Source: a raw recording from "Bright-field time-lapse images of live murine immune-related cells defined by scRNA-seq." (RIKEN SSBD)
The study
Single live mouse cells were filmed in bright field, then isolated by an automated cell picker and profiled by single-cell RNA sequencing, which gave each cell its type. One set covers three cell lines (T cell, leukemia, hematopoietic progenitor); another covers primary CD4+ T, CD8+ T and B cells.

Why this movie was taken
It is one of many recordings in a collection pairing label-free movies with sequencing-defined cell types; it was not chosen for a particular event. It shows one cell assigned to the T cell line, imaged in a mixture of the three lines (inferred from the file name). Greyscale transmitted light, Nikon Ti2-E, 20x objective, one focal plane; brightness is optical contrast and depends on focus, not a reporter. 30 frames, 1 min apart, 0 to 29 min. The field is a 32 x 32 µm crop, enlarged 4x (0.08 µm per pixel as shown; original 0.32), so fine detail is limited. Contrast is fixed; no frames were dropped or averaged. The crop appears re-centred on the cell in each frame (inferred), so travel cannot be read. No treatment or control is recorded; medium, temperature and substrate are unknown.

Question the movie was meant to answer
No specific question is recorded; neutrally, what do the shape, outline and internal texture of this cell look like over 29 min, and do they change?

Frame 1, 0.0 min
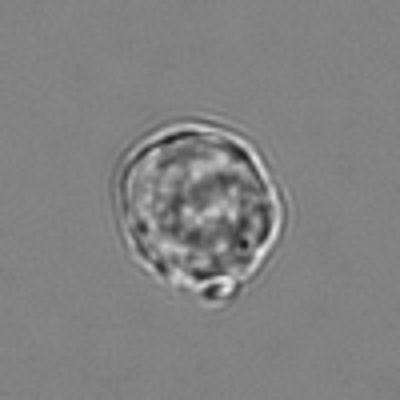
This is a single mouse lymphoid cell, later assigned by its transcriptome to the T cell line. Such a cell packs a large nucleus inside a thin shell of cytoplasm holding mitochondria and vesicles. Beneath its membrane, an actomyosin cortex sets the outline: even tension rounds the cell, while local actin assembly or weakening of the membrane-cortex bond lets it push out ruffles, blebs or a trailing uropod. In other T cells, polarity builds when these activities segregate to opposite ends. With no stimulus recorded, the movie samples the cell's spontaneous behaviour over half an hour, and re-centring hides any migration.

At the start the cell is nearly round and about 13 µm across, large enough for a growing, cycling lymphoid cell rather than a small resting one. Its continuous, sharp margin suggests an intact membrane under fairly even tension, with slight angles along one flank. One pole breaks the symmetry: a compact, refractile knob some 2–3 µm wide projects there beside a rougher stretch of edge. It could be a bleb, a folded ruffle, a small uropod or attached debris; whether it changes will help decide. The mottled interior mixes nuclear and cytoplasmic contrast, with a few dense granules, probably vesicles or lipid droplets, near the periphery. No nuclear boundary can be traced confidently.

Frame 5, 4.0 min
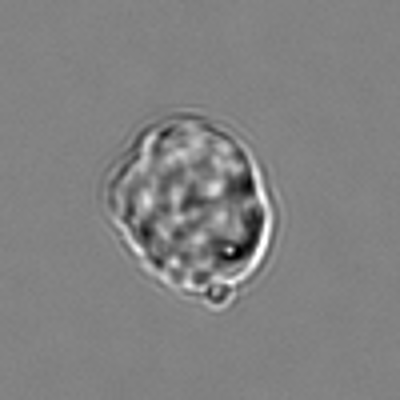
The T cell is reshaping its cortex from minute to minute, with a consistent axis: lobes form away from the knob while the knob stays at one pole. By 1 min a broad lobe bulges from one flank, set off by a sharp notch. At 2 min the far end is wider, the knob end tapers, and the notch lies slightly closer to the knob; by 3 min it has smoothed out. At 4 min a new shoulder-edged lobe stands out on that same flank.

Such repeated lobes probably arise where local actin assembly, or pressure behind weakened cortex, pushes the membrane out, while contractile cortex restrains the notch. In migrating T cells, similar constrictions pass rearward, but with travel hidden that is only a possibility here.

The knob's four-minute persistence makes a single short-lived bleb less likely; a small uropod or attached debris remains possible. A dense granule stays near it, arguing against large-scale rolling, and its change from dark to bright-centred probably reflects focus.

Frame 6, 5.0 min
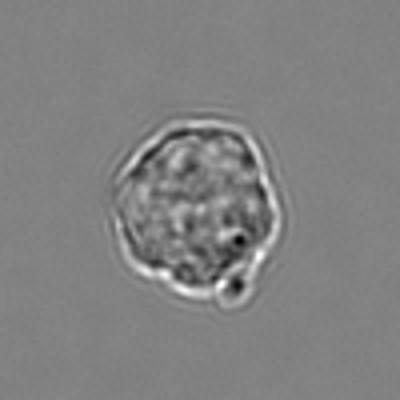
The T cell evens out its outline within a minute, mainly by filling in around its flank lobe, while the knob end becomes more sharply set off. The lobe's tip stays about as far from the cell's middle as at 4 min, but the shoulder next to it disappears and the body widens by about 1 µm at the knob end and on the opposite side, leaving a smoother, slightly angular contour. Cytosol probably spread into the recesses as local cortical tension eased; a partial tilt of the cell would look similar. A small new notch marks the same flank, nearer the knob. It could be a remnant of the lobe's base or a separate constriction, and one frame cannot tell.

The knob now looks rounder and about 3 µm wide, and on one side the cell margin curves inward and runs into it like a neck. That continuity favours a cell-made protrusion, such as a small uropod or persistent bleb, over loosely attached debris. However, the knob and nearby granule both turned dark-centred together, so a focus shift may account for some of the apparent enlargement.

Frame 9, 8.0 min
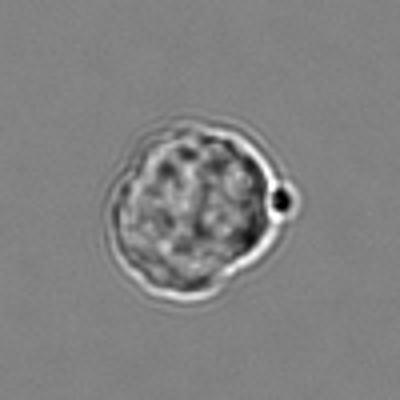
The T cell has turned, carrying its knob and an internal granule around together. Between 6 and 7 min both swing by roughly 40-50° in the same direction, with little turning before and a smaller further shift of the knob afterward. Shared motion favours rotation of the cell over the knob sliding along its surface, and means the earlier argument against large-scale rolling does not hold beyond those first minutes. Passive tumbling under weak adhesion or cortical contractions could drive it. By 8 min the granule can no longer be identified, probably because it left the focal plane.

The knob now looks like a rounded bead on a narrow contact, which weakens the uropod reading; a persistent bleb, membrane-bound fragment or firmly attached particle fits better, and its strengthened contrast may reflect focus.

The cortex also keeps remodelling: at 7 and 8 min a broad lobe lies away from the knob between two shallow notches, consistent with protrusion beside contractile zones.

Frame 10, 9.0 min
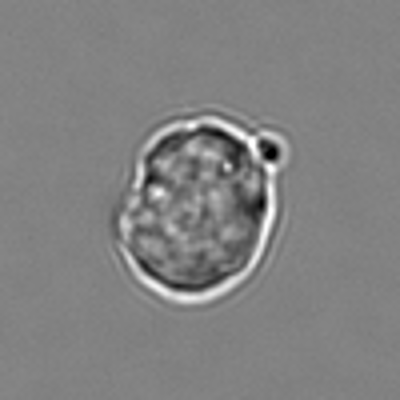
The T cell keeps turning and lengthens while its cortex smooths one constriction and roughens another area. The knob swings about 30-35° around the cell in one minute. A bright-centred granule is visible again near the knob, and compared with their places at 7 min the knob and this granule have both moved roughly 50-60° the same way. It is therefore probably the granule lost at 8 min, and the pair's shared path supports turning of the whole cell over several minutes rather than sliding of the knob. A dark peripheral patch may shift similarly, but the interior texture changes too much to test rigid rotation. Passive rolling under weak adhesion or uneven cortical contraction remain possible.

The outline goes from nearly round to an oval about 1.2 times longer than wide. The notch on the knob side of the earlier lobe has flattened, probably as its cortex relaxed, while the opposite flank stays indented beside a faint, irregular margin that could be a small ruffle or membrane tilted out of focus. The knob stays firmly attached through the turn, but a distinct border still separates it from the cell, so its origin is unsettled. A focus shift may explain the granule's bright centre and the darker inner rim.

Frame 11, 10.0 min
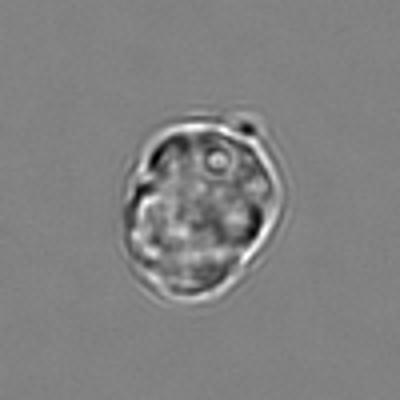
The T cell's cortex has become more divided, with separate bulges and constrictions around much of the margin while the overall oval shape persists. A lobe now caps the end away from the knob, with shoulders on both flanks. On the previously irregular flank, a bright arc lies inside a thin outer margin. This could be membrane lifted off its old cortex, as in a bleb, or a ruffle folded over the cell; one plane cannot separate them. Uneven actomyosin contraction probably drives this reshaping.

The knob and nearby granule shift together by roughly 20° around the cell, which fits continued turning. The dark patch on the neighbouring flank does not follow, so the cell is deforming or tilting as well, and that patch is poor support for the earlier rigid rotation.

The knob looks smaller and flatter against the margin, perhaps tilting out of plane or partly retracting. The granule's new ringed appearance indicates defocus, so neither apparent size change is reliable.

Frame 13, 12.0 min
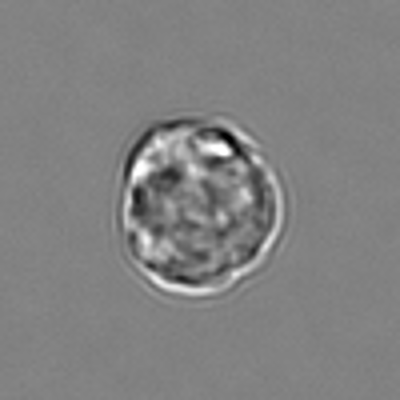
The T cell loses its knob from the outline within a minute, tightens one flank strongly, then smooths out again. By 11 min the knob no longer projects, and a sharp notch on the flank below its former site separates two broad lobes; by 12 min the cell is rounder and only a shallow dent remains, nearer the end away from that site. The constriction probably relaxed as cortical tension evened out, though a contractile zone moving along the cortex could look similar.

The knob was drawn in, shed, or rolled over the cell face. At 11 min a compact dark body lies just inside the margin, roughly 35° around the cell from the knob's last position. It resembles the knob's dark core and could be the knob seen over the cell, but it cannot be followed to 12 min. At 12 min a strongly refractile body about 2-3 µm wide lies inside the margin near the old site. However, it sits on a stretch where the whole rim has reversed to dark outside and bright inside, running over that end and down the opposite flank. That reversal suggests this side of the cell lies at a different height, so the body may be bright rim or a membrane fold and is weak evidence for an overlapping knob. The ringed granule is lost too.

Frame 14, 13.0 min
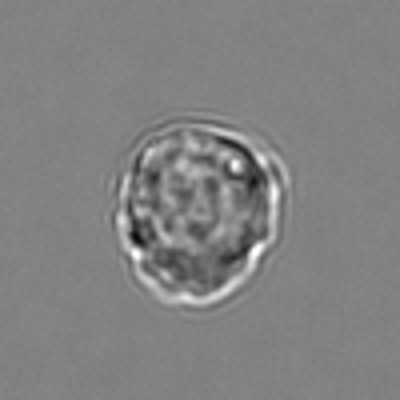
The T cell narrows on both flanks, setting off a broad lobe at the end away from the knob's former site. Two notches now face each other across its roughly 10 µm base. One may be the 12 min dent moved about 2.5 µm toward the knob's old side; the other has newly sharpened. Paired constriction probably reflects actomyosin contraction on both flanks, with cytoplasm filling the lobe. A furrow of division is possible in principle, but such notches have relaxed within minutes before.

The notch and refractile body appear displaced in opposite directions around the margin, so simple rotation cannot explain both, provided they are the same structures. That body is replaced by a bright-centred granule about 1 µm wide, resembling the earlier ringed granule and weakening the overlapping-knob interpretation. A faint outer contour beside it could be a thin membrane fold. The dark-edged bulge on the opposite shoulder is gone, through retraction or a focus shift that also changed the interior.

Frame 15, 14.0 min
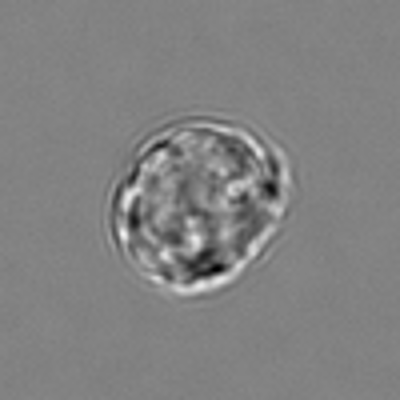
The T cell releases the paired constriction within a minute, and its far lobe merges back into the body. Both notches are gone: the flank nearer the knob's former side is now almost straight, and the opposite one is smoothly rounded. Release without deepening makes a division furrow less likely and fits the brief cortical contractions seen earlier, probably actomyosin tightening and then relaxing.

Membrane activity appears elsewhere at the same time. On the shoulder near the knob's former site, the faint outer contour has become a distinct angular margin about 1–1.5 µm outside a bright inner arc, with a dark gap between. A similar, thinner double edge has appeared on the opposite flank. Cytoplasm displaced from the lobe may be lifting membrane off its cortex there, as in shallow blebs; ruffles or a tilt of the cell would look alike.

The bright granule is replaced by a curved bright structure nearly 2 µm away, possibly the same body out of focus, so turning cannot be judged.

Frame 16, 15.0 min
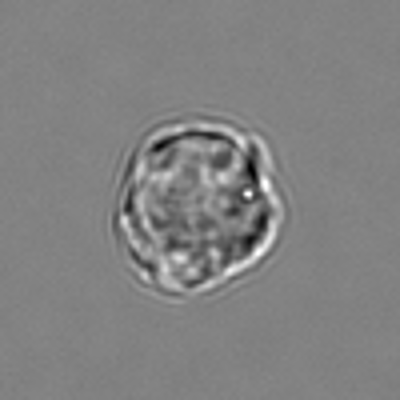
The T cell keeps its membrane folded or lifted on two sides while drawing in slightly overall, narrowing by about 1 µm across these flanks. On the shoulder beside the granule, the outer margin now looks like a thin flap: it meets the rounded body at a sharp notch, encloses a dark gap and kinks inward near the granule. On the opposite flank, the double edge has lengthened and widened to about 1.5 µm. Their persistence for another minute favours real surface structures over a passing focus effect. Flattened, angular contours fit actin-supported ruffles somewhat better than pressure-rounded blebs, though one plane cannot decide. The previously straight flank now bends, with a shallow inward stretch toward the far end, probably renewed local cortical tension.

A compact bright granule, under 1 µm wide, reappears about 1 µm from the earlier curved structure, supporting one body passing through focus. A rounder, grey body about 1.5 µm wide under the adjacent cortex could be a vacuole. The repositioned dark crescents may reflect tilt.

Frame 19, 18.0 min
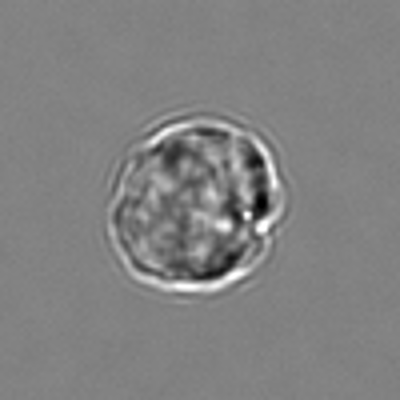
The T cell consolidates one of its surface folds into a broad side lobe while the rest of its cortex evens out. The flap beside the granule keeps its double contour through 16 and 17 min, swelling outward, and by 18 min has become a smooth-edged bulge ending at a sharp notch close to the granule. Persistence over about four minutes supports a real protrusion. Its rounding suggests that cytoplasm entered it, so it is no longer a simple thin ruffle. It has also outlasted a typical bleb: in other cells blebs expand in 10-30 s and retract within 1-2 min (PMC4632591), and in T cells with reduced Arp3 the cycle takes under a minute (PMC7028084). A filled lobe or fold held by a contractile cortex at the notch is likelier, although blebs renewed at one site between frames would look alike.

Elsewhere, protrusions are shorter-lived: a blunt lobe crowns the neighbouring pole at 16 min and is absorbed by 17 min, as the cell stretches obliquely. By 18 min it is nearly round again, and the opposite flank's double edge is reduced to shallow dents.

The granule goes from ringed to compact while staying within about 2 µm, probably moving through focus without large turning. The suspected vacuole cannot be followed.

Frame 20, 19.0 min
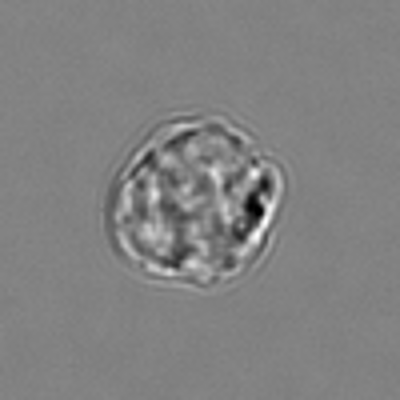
The T cell abruptly reorganises its side lobe. The sharp notch beside the granule is gone from its old position, and a new one sets off the lobe's opposite end, about 5 µm away around the margin. Turning does not explain the jump: the dark crescent under the neighbouring cortex stays within about 10° of its place, and a ringed body that is probably the granule, now out of focus, lies roughly 20° around in the opposite direction. More likely the old constriction relaxed while actomyosin tightened at a new site. A constriction that travelled between frames is also possible, since in non-adherent Dictyostelium bends of the outline run rearward at about 35 µm per minute (PMC3305346), fast enough to cover this distance unseen.

The rest of the cortex is active too: the far shoulder flattens with a double edge, and a small blunt bump appears on the flank below the lobe, probably a new bleb or ruffle. If the ringed body is instead the earlier suspected vacuole, the granule has been lost. The dimmer rim also suggests a focus change.

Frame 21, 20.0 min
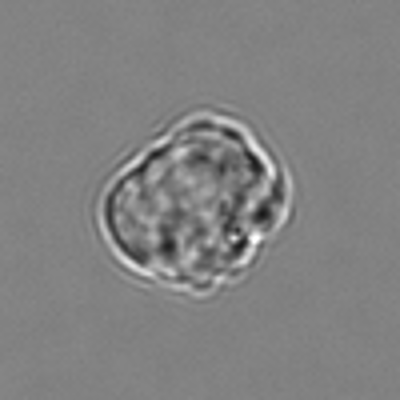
The T cell shifts its constriction back beside the granule and becomes more angular as protrusion spreads to other parts of its cortex. The notch at the lobe's far end has smoothed out, while a sharp, bright-edged one returns about 6 µm away. The granule, now compact and bright, stays within about 1 µm of the ringed body, and the small blunt bump keeps its place. These landmarks argue against turning in this minute too and favour one actomyosin constriction relaxing as another tightens, or one running along the cortex between frames.

The side lobe remains as a thin-edged bulge partly overlapped by the neighbouring shoulder. Between that shoulder and a straightened flank, a broad cap has pushed out, with an inner arc about 1.4 µm beneath its margin. It could be membrane lifted off its cortex or an actin-filled ruffle. The brighter rim suggests refocusing, which may exaggerate the double contour but not the new outline.

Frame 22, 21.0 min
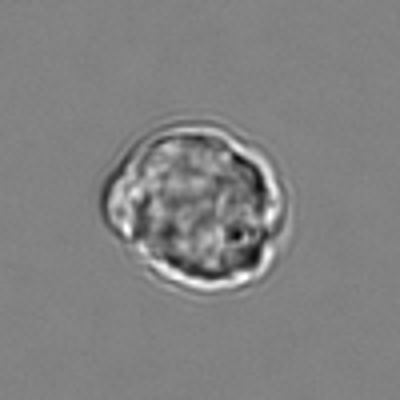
The T cell constricts a second flank, setting off a bulge at the pole opposite the granule, without turning. The broad cap draws back by up to about 1 µm and loses its inner arc, leaving a smooth curve and a shallow dent beside the neighbouring shoulder, while the small blunt bump is absorbed into an even margin. The new bulge, about 2 µm deep and 6-7 µm long, ends at a sharp notch. Its tip reaches hardly farther out than that pole did a minute earlier, gaining about 0.5 µm on one side, whereas the flank beside it has drawn in by roughly 1-1.5 µm. The bulge is therefore carved out mainly by a new constriction rather than pushed forward. The granule and its adjacent notch stay within roughly 1 µm of their places, so the cap was not simply carried around.

Actomyosin contraction on the flank probably made the notch, and some cytosol may have moved into the pole as the cap drew back. The bulge's dark margin and bright interior suggest it lies at a different height from the rest of the rim, so tilt may exaggerate it. The old side lobe persists only as a thin crescent. Two constrictions now coexist about 11 µm apart, but similar pairing at 13 min released within a minute, so division is not implied.

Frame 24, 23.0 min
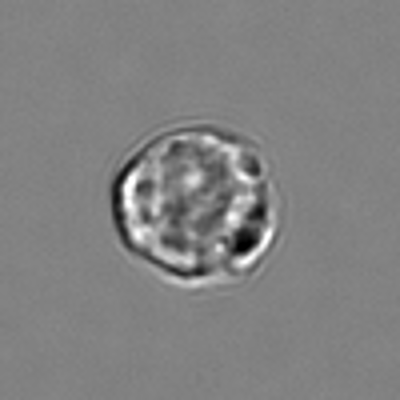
The T cell first releases both constrictions, then rounds up and lifts or folds its surface on the granule side. By 22 min both notches are gone, the granule-side flank is almost straight, and the bulge opposite has broadened into a blunt lobe about 14-15 µm from the far flank. Cytoplasm probably filled a region of softened cortex. This release again argues against a division furrow.

By 23 min the lobe has drawn in and the cell is nearly round, about 13 µm across, as cortical tension probably evens out. Its projected area is roughly a sixth smaller than a minute before, but over most of the margin the rim has changed to dark outside and bright inside, so tilt or defocus may account for part of that shrinkage. On the granule side, two dark pockets about 2 µm wide now lie between a bright inner boundary and a thin outer margin. They could be blebs, ruffle folds or vacuoles, and the same focus change may exaggerate them.

A bright granule beside a renewed notch lies about 1.5 µm from the 21 min one. If they are the same pair, the cell turned by roughly 20-30°, but the notch was absent at 22 min, so a newly formed constriction is equally plausible.

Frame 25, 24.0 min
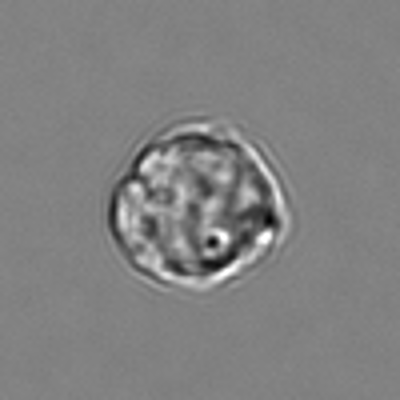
The T cell resolves the folded surface on its granule side into a taut, angular margin, while a new constriction tightens on the opposite flank. The paired dark pockets are gone within a minute, which makes long-lived vacuoles less likely than shallow blebs or ruffle folds that opened out. One dark wedge remains under the new corner, 2-3 µm from the larger pocket, so that pocket may have narrowed rather than vanished; a focus shift could also have altered both. The margin there now runs almost straight to a blunt corner. The cell is about 14 µm wide, so some stored membrane may have unfolded outward, perhaps supported by local actin assembly.

The notch beside the granule has smoothed out, while a new one lies roughly 10 µm away. The granule, now dark-centred within a bright ring, probably through defocus, stays within about 1.5 µm of its place. If it is the same body, the constriction site changed without much turning, consistent with separate patches of actomyosin relaxing and contracting. A double edge along the adjoining shoulder could be a new ruffle or lifted membrane.

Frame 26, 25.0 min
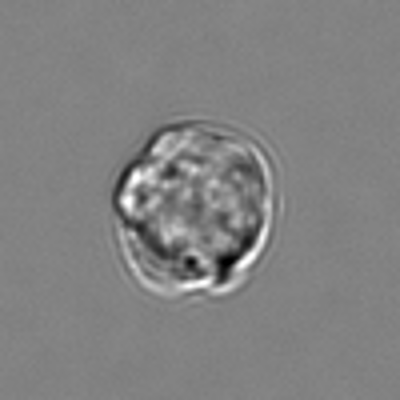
The T cell turns partway and shows a clear lobe as the angular margin from the previous minute rounds off. The granule shifts about 2-2.5 µm (roughly 30°) around the cell. The existing notch and the dark wedge from the former corner seem to move the same way by about 20° and 50°. If these are the same structures, the cell turned while its surface deformed, since rigid rotation would move all three by the same angle.

The lobe lies ahead of the granule, between new notches. Its smooth outer margin is about 2 µm beyond a dark inner boundary, and it lacks the mottled, organelle-rich texture of the body. A bleb, with membrane lifted off its cortex and filled by cytosol, is possible. However, the cell is less than 1 µm wider in the lobe's direction and its projected area is unchanged, so the mottled body may instead have drawn back from an edge already in place, or a thin sheet or fold may have tilted into view. The rim there was dark-edged a minute ago and is not now, which points to a change of height or focus. The faint parallel lines inside could be folds or optical fringes.

The former straight edge is now evenly curved, so the corner was probably a transient fold. The older notch has become shallower, consistent with cortical relaxation there.

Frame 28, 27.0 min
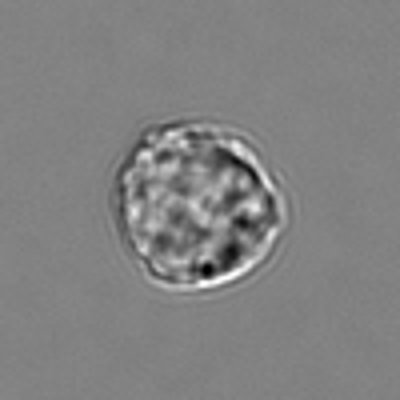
The T cell's clear lobe disappears into the mottled body, and its surface activity then shifts to another part of the cortex. By 26 min the lobe's inner boundary has broken up and mottled cytoplasm extends almost to a margin that has not drawn in. The region was therefore taken in by filling, as when a bleb's old cortex disassembles beneath a new one, although a fold opening or tilting could look similar.

At that minute the cell is stretched, roughly 14.5 by 12 µm, with a knob-like bud about 2.5 µm wide beside the granule-side notch, 2.8 µm from the granule. By 27 min bud and notch are gone from the outline and the cell is rounder. The bud could have been a small bleb or fold that was drawn in. However, a dark body now lies just inside the margin, about as far from the granule as the bud was, and both have moved roughly 15° the same way. The bud may thus have swung over the cell face as the cell tilted, which would make it a lasting structure.

A blunt corner with a small dent marks the adjoining flank, beside a flattened margin, too far round to be the bud carried there by such a small turn; a new constriction is likelier. The granule's darker core probably reflects focus.

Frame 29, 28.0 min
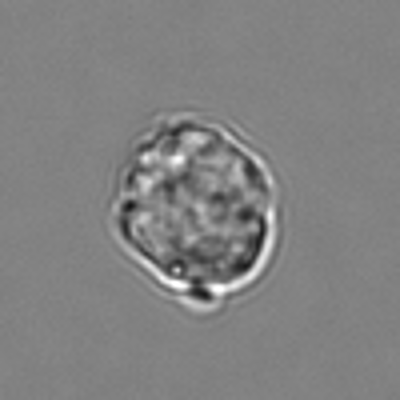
The T cell shows a small bud beside its granule while the cortex on either side pulls taut. The bud is about 3 µm wide and stands 1-1.5 µm beyond the margin. It lies 2.8 µm from the granule, the same spacing as the bud at 26 min and close to that of the dark body inside the margin at 27 min, and both bud and granule have moved roughly 30° the same way. The simplest reading is one lasting structure that rolled over the cell face and came back into profile as the cell turned. A fresh bleb pushed out at the same place, where the straightened flank suggests local contraction, remains possible.

The bright rim breaks at the bud's base, where a dark narrow link seems to run inward. That fits a protrusion still joined to the cytoplasm, although an attached particle over the edge could look similar. The bud resembles the early knob and is about as far from a granule, but it sits on the other side of it. If granule and body are the same pair, the cell must also have rolled over, so identity with the knob is unproven. The blunt corner has rounded off, leaving at most a shallow dent.

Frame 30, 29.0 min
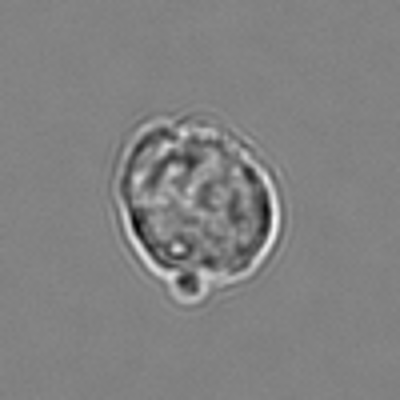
The T cell ends the recording with its bud rounded up and standing farther out, while its opposite end reorganises into a smooth lobe. The bud is still about 3 µm wide but now stands roughly 2 µm beyond the margin on a narrowed base, with the cell's bright rim curving out around it. Cytosol pressed through a cortical gap could inflate such a protrusion, with contractile cortex holding its neck. An attached body tilting into profile would look much the same, and its likeness to the opening knob keeps that option alive. The dark link of the previous minute is no longer distinct, so continuity with the cytoplasm is unproven.

The granule lies 1-2 µm deeper in the cell, yet it and the bud remain 2.7 µm apart and shift only about 5-15° around the margin, giving little sign of large turning. Their constant spacing fits a bud that lasts several minutes, longer than a single bleb usually does. At the far end, the rough flank becomes a smooth bulge beside a new notch and a double-edged margin, probably another lobe or opened fold. The cell thus remains mostly rounded, with changing local protrusions and no division.

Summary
This T-line cell stays mostly rounded for 29 min while its surface keeps changing shape. An actomyosin cortex under the membrane probably drives this: contracting patches make notches, while weakened or actin-building patches bulge. At 0 min the cell is about 13 µm across, with a refractile knob at one pole. Flank lobes come and go by 5 min. The knob swings about 120° around the cell between 6 and 10 min, with a granule moving the same way in the frames where both are seen, so the cell probably turns. By 10 min it is oval and lobed, and by 11 min the knob has left the outline. Paired notches at 13 min release by 14 min. A fold then persists and rounds into a side lobe by 18 min, and notches jump between sites at 19-21 min without matching turns of the cell. The cell is nearly round at 23 min, though pocketed on one side. A clear lobe appears at 25 min and fills by 26 min with little change of outline. A bud projects at 26, 28 and 29 min, probably one structure that tilts over the cell face at 27 min. No division or sustained elongation occurs.

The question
The movie answers partly. Overall shape is clear: the cell is round to slightly oval, about 12-15 µm across and never more than about 1.3 times longer than wide, and it begins and ends at similar size (0 and 29 min). The outline clearly changes within single minutes, from fairly smooth with one knob (0 min), to lobed (10 min), to nearly round with a notch (18 min), to pocketed (23 min), to budded (29 min). Internal texture stays mottled, with bright or ringed granules, and its pattern is kept less from one minute to the next than in three other cells of this line. Focus and tilt contribute to that, and no nuclear boundary can be traced. One plane cannot reliably separate blebs, ruffles and folds. Re-centring hides migration, and one cell cannot define its type.

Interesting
1. Notches sharpen and vanish within 1-2 min, sometimes in pairs (13-14 and 21-22 min), and jump 5-6 µm at 18-20 min while the granule does not follow. The cortex may contract in local pulses or carry travelling waves; in non-adherent Dictyostelium such waves move at about 35 µm per minute (PMC3305346), too fast to follow here. The shape changes are clear; the mechanism is moderately likely. Film myosin light chain and F-actin reporters at 5 s intervals, with and without blebbistatin.

2. A bud stays 2.7-2.8 µm from a granule at 26, 28 and 29 min, and at 27 min a dark body inside the margin takes its place. This suggests a lasting structure, longer-lived than usual blebs (1-2 min; PMC4632591): a small uropod-like pole, a membrane fragment or an attached particle. Confidence is moderate for persistence and low for identity. It resembles the opening knob, but lies on the other side of the granule. Cytosolic and membrane dyes with photobleaching would test continuity; ezrin and centrosome labels would test polarity, since the centrosome sits in the uropod of migrating T cells (PMC4386920).

3. A granule-like body shifts around the periphery by roughly 160° between 13 and 29 min, opposite to the early turn of the knob. The cell may turn slowly, or the granule may move through the cytoplasm. Confidence is low because its look changes with focus and it is lost at 11-12 min. A nuclear label and a surface bead, imaged in 3D, would separate the two.

